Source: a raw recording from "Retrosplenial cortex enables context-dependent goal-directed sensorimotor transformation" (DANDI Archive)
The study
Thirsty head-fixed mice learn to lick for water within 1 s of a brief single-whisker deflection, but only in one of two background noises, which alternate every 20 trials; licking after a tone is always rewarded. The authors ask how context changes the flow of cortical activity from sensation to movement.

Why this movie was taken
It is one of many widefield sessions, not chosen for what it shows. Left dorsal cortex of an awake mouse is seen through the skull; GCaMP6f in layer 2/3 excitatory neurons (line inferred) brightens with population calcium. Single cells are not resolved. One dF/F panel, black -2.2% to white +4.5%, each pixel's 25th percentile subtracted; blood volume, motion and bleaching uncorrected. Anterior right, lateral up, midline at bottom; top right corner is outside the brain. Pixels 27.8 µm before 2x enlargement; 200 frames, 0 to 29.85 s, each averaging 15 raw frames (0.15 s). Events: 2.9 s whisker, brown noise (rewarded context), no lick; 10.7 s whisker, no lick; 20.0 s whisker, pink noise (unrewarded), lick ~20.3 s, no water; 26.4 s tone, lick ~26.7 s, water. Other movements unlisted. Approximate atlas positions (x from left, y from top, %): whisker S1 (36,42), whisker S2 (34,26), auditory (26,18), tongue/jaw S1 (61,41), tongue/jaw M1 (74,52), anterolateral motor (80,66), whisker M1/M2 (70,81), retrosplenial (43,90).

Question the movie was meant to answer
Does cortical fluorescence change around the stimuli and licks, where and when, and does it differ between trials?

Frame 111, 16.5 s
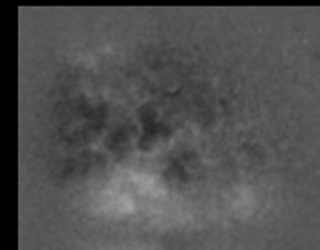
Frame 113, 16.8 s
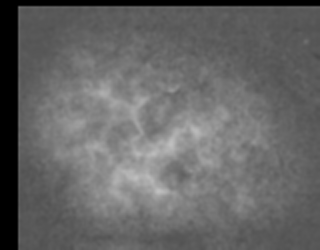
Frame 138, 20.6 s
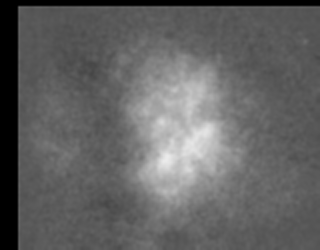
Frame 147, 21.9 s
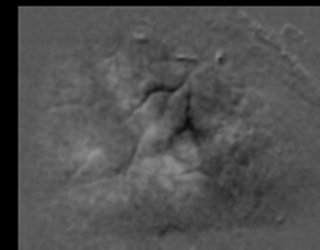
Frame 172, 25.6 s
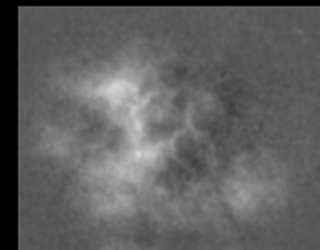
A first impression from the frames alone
One fixed limb patch stays depressed for seconds after the strong bursts, and new activity skirts it. In the frames, the same small patch is the dark limb focus at 15.3 s and is still low at 16.2 and 16.5 s. It remains a dim hole when nearly the whole hemisphere is recruited at 16.8–17.0 s. After the false-alarm burst it is dark again at 24.6 and 25.5 s, and the 26.1 s activity runs around it before limb cortex bursts at about 26.5 s. The notes treat these as separate troughs. Inference: the most active limb tissue may pass through a long post-activation depression (adaptation or recurrent inhibition) that diverts following waves. Alternatively, haemoglobin may clear slowest where demand was greatest. Surface vessels had already faded by 16.2 s, so large-vessel darkening alone does not explain the hole at 16.8 s, but capillary or venous volume could.

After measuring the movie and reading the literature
Dim limb-cortex patch still follows passing waves
Twice in half a minute of one recording, the same small spot, probably limb cortex, sat about half to nine tenths of a percent dimmer than its surroundings for two to three seconds, yet passing activity brightened it about as much as its neighbours, so the idea that activity detours around it is not supported.

The decisive tests, haemoglobin correction, paw video and a paw stimulus during the low state, cannot be run on these files. What follows is what the pixels allow.

The first reader saw one patch of presumed limb cortex stay dark after strong bursts, with later activity passing around it. The patch is real in 2 of 2 named episodes: the centres at 15.15-17.1 s and 23.7-26.25 s agree within about 60 µm, and it lies roughly 0.5-0.9% dF/F below its surround. Part of the contrast comes from bright vessels in that surround.

The two claims that made it interesting are not supported. After 0 of 3 large bursts is the patch low in the first three seconds; it is level or brighter than its ring. And in 2 of 2 waves the patch brightens about as much as its ring: 1.89% against 2.06%, and 2.66% against 2.68%. It starts from a lower level, which by eye looks like a detour. This is weaker than a proof of normal excitability. Slopes near 1 are common at other locations, scattered light promotes them, and against distant rings the patch's slope is 10-19% below its usual value. A mild depression remains possible; diversion of waves is not shown.

What sets the lower level is unresolved. In the GFP mouse, which cannot report calcium, deep vessel-patterned darkening follows 2 of 2 events compared, with fixed foci about 1% below their surround. Blood can therefore make fixed, seconds-long holes, and this may account for most of the first episode. A calcium part is suggested because 28 of 34 low frames are still ones, and the patch jumps 0.95% in one frame at tone onset with little motion, where 0 of 744 GFP locations move more than 0.6% in low-motion frames. But that jump is the start of new activity and does not tell what the low state was. The abrupt entry coincides with motion, and 72 of 100 still frames are not low. My preferred account, at 55%, is blood-volume change plus a drop in limb-related activity after movement, with broad waves added. The limb identity and the drop in activity are inferences.

It repeats weakly in 1 of 5 other movies, the same mouse at about half depth. The averaging, baseline subtraction and smoothing cannot switch a hole on and off, though they can alter its depth.

The passages read in the source paper do not describe it. Nearest known work is heterogeneous haemodynamic occlusion (PMC12119086) and linear addition of broad and local signals (PMC6510533). What is left is one more example, of low interest.

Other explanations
(a) Blood volume alone, slowest to clear here: 28%. FOR: GFP holes as deep, fixed and recurring; 14 plateau holes with slope near 1 in that clip, versus 7 here; the first episode lies inside a large dark trough and recovers gradually by ~17.4 s. AGAINST: low maps do not match burst maps (r -0.15 to 0.21); the patch-ring trace does not follow large-vessel contrast (r -0.03), though capillary volume could differ.
(b) Post-activation depression that diverts waves: 10%. FOR: lows come seconds after two bursts; slope against distant rings 10-19% below usual. AGAINST: 0 of 3 bursts followed by a low in the first 3 s; 2 of 2 waves raise the patch about as much as its ring.
(c) Baseline subtraction, clipping or display: 4%. A fixed offset cannot switch with time; second episode is not clipped.
(d) Movement of the image: 3%. Edge motion is at the 12th (first) and 42nd (second) percentile, median of frames; the second entry is contaminated.

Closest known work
Nearest: PMC12119086 (opened, passages): GFP signals from haemodynamic occlusion are spatially heterogeneous and can match sensor signals in size. Same: dark foci without calcium. Differs: V1/ACC onset averages.
PMC6510533 (opened, passages): ongoing and visually evoked widefield activity add linearly. Same: a broad signal adding to a local one. Differs: visual cortex, many trials.
PMC8490437 (opened, passages): colliding waves in anaesthetised mouse S1 sum sublinearly, as rival (b) predicts, at a faster scale.
PMC7026117 (opened, passages): limb and whisker S1 motifs alter evoked variability; cites sensory events silencing spontaneous activity for seconds.
PMC13313688 (opened): source, not reported in passages read.
Left as new: only an example, one limb patch twice in one clip.

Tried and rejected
Static offset or clipping as cause. Large-vessel contrast as the driver: r -0.03. Low map as negative of burst map: r -0.15 to 0.21. Unit slope as a special signature: rejected, 43-52% of locations share it. Fast entry as proof of calcium: rejected, high-motion frames. Halved frame-to-frame noise as a floor signature: weak, 7th-13th percentile. Uniqueness: longest hole in this clip by the merged-event search, but 15 of 2280 sampled points, some adjoining the patch, have runs that long, and GFP has comparable holes. Data processing: averaging 15 frames hides events <0.15 s and blurs wave order; 0.8 px smoothing is far smaller than the patch; the per-pixel 25th-percentile baseline can shift the depth of the hole by a constant but cannot switch it on and off; a single 30 s excerpt makes recurrence rates unknowable; one projection through skull mixes neighbouring light. Searches for post-activation suppression, resting limb S1 and local off periods found no match.

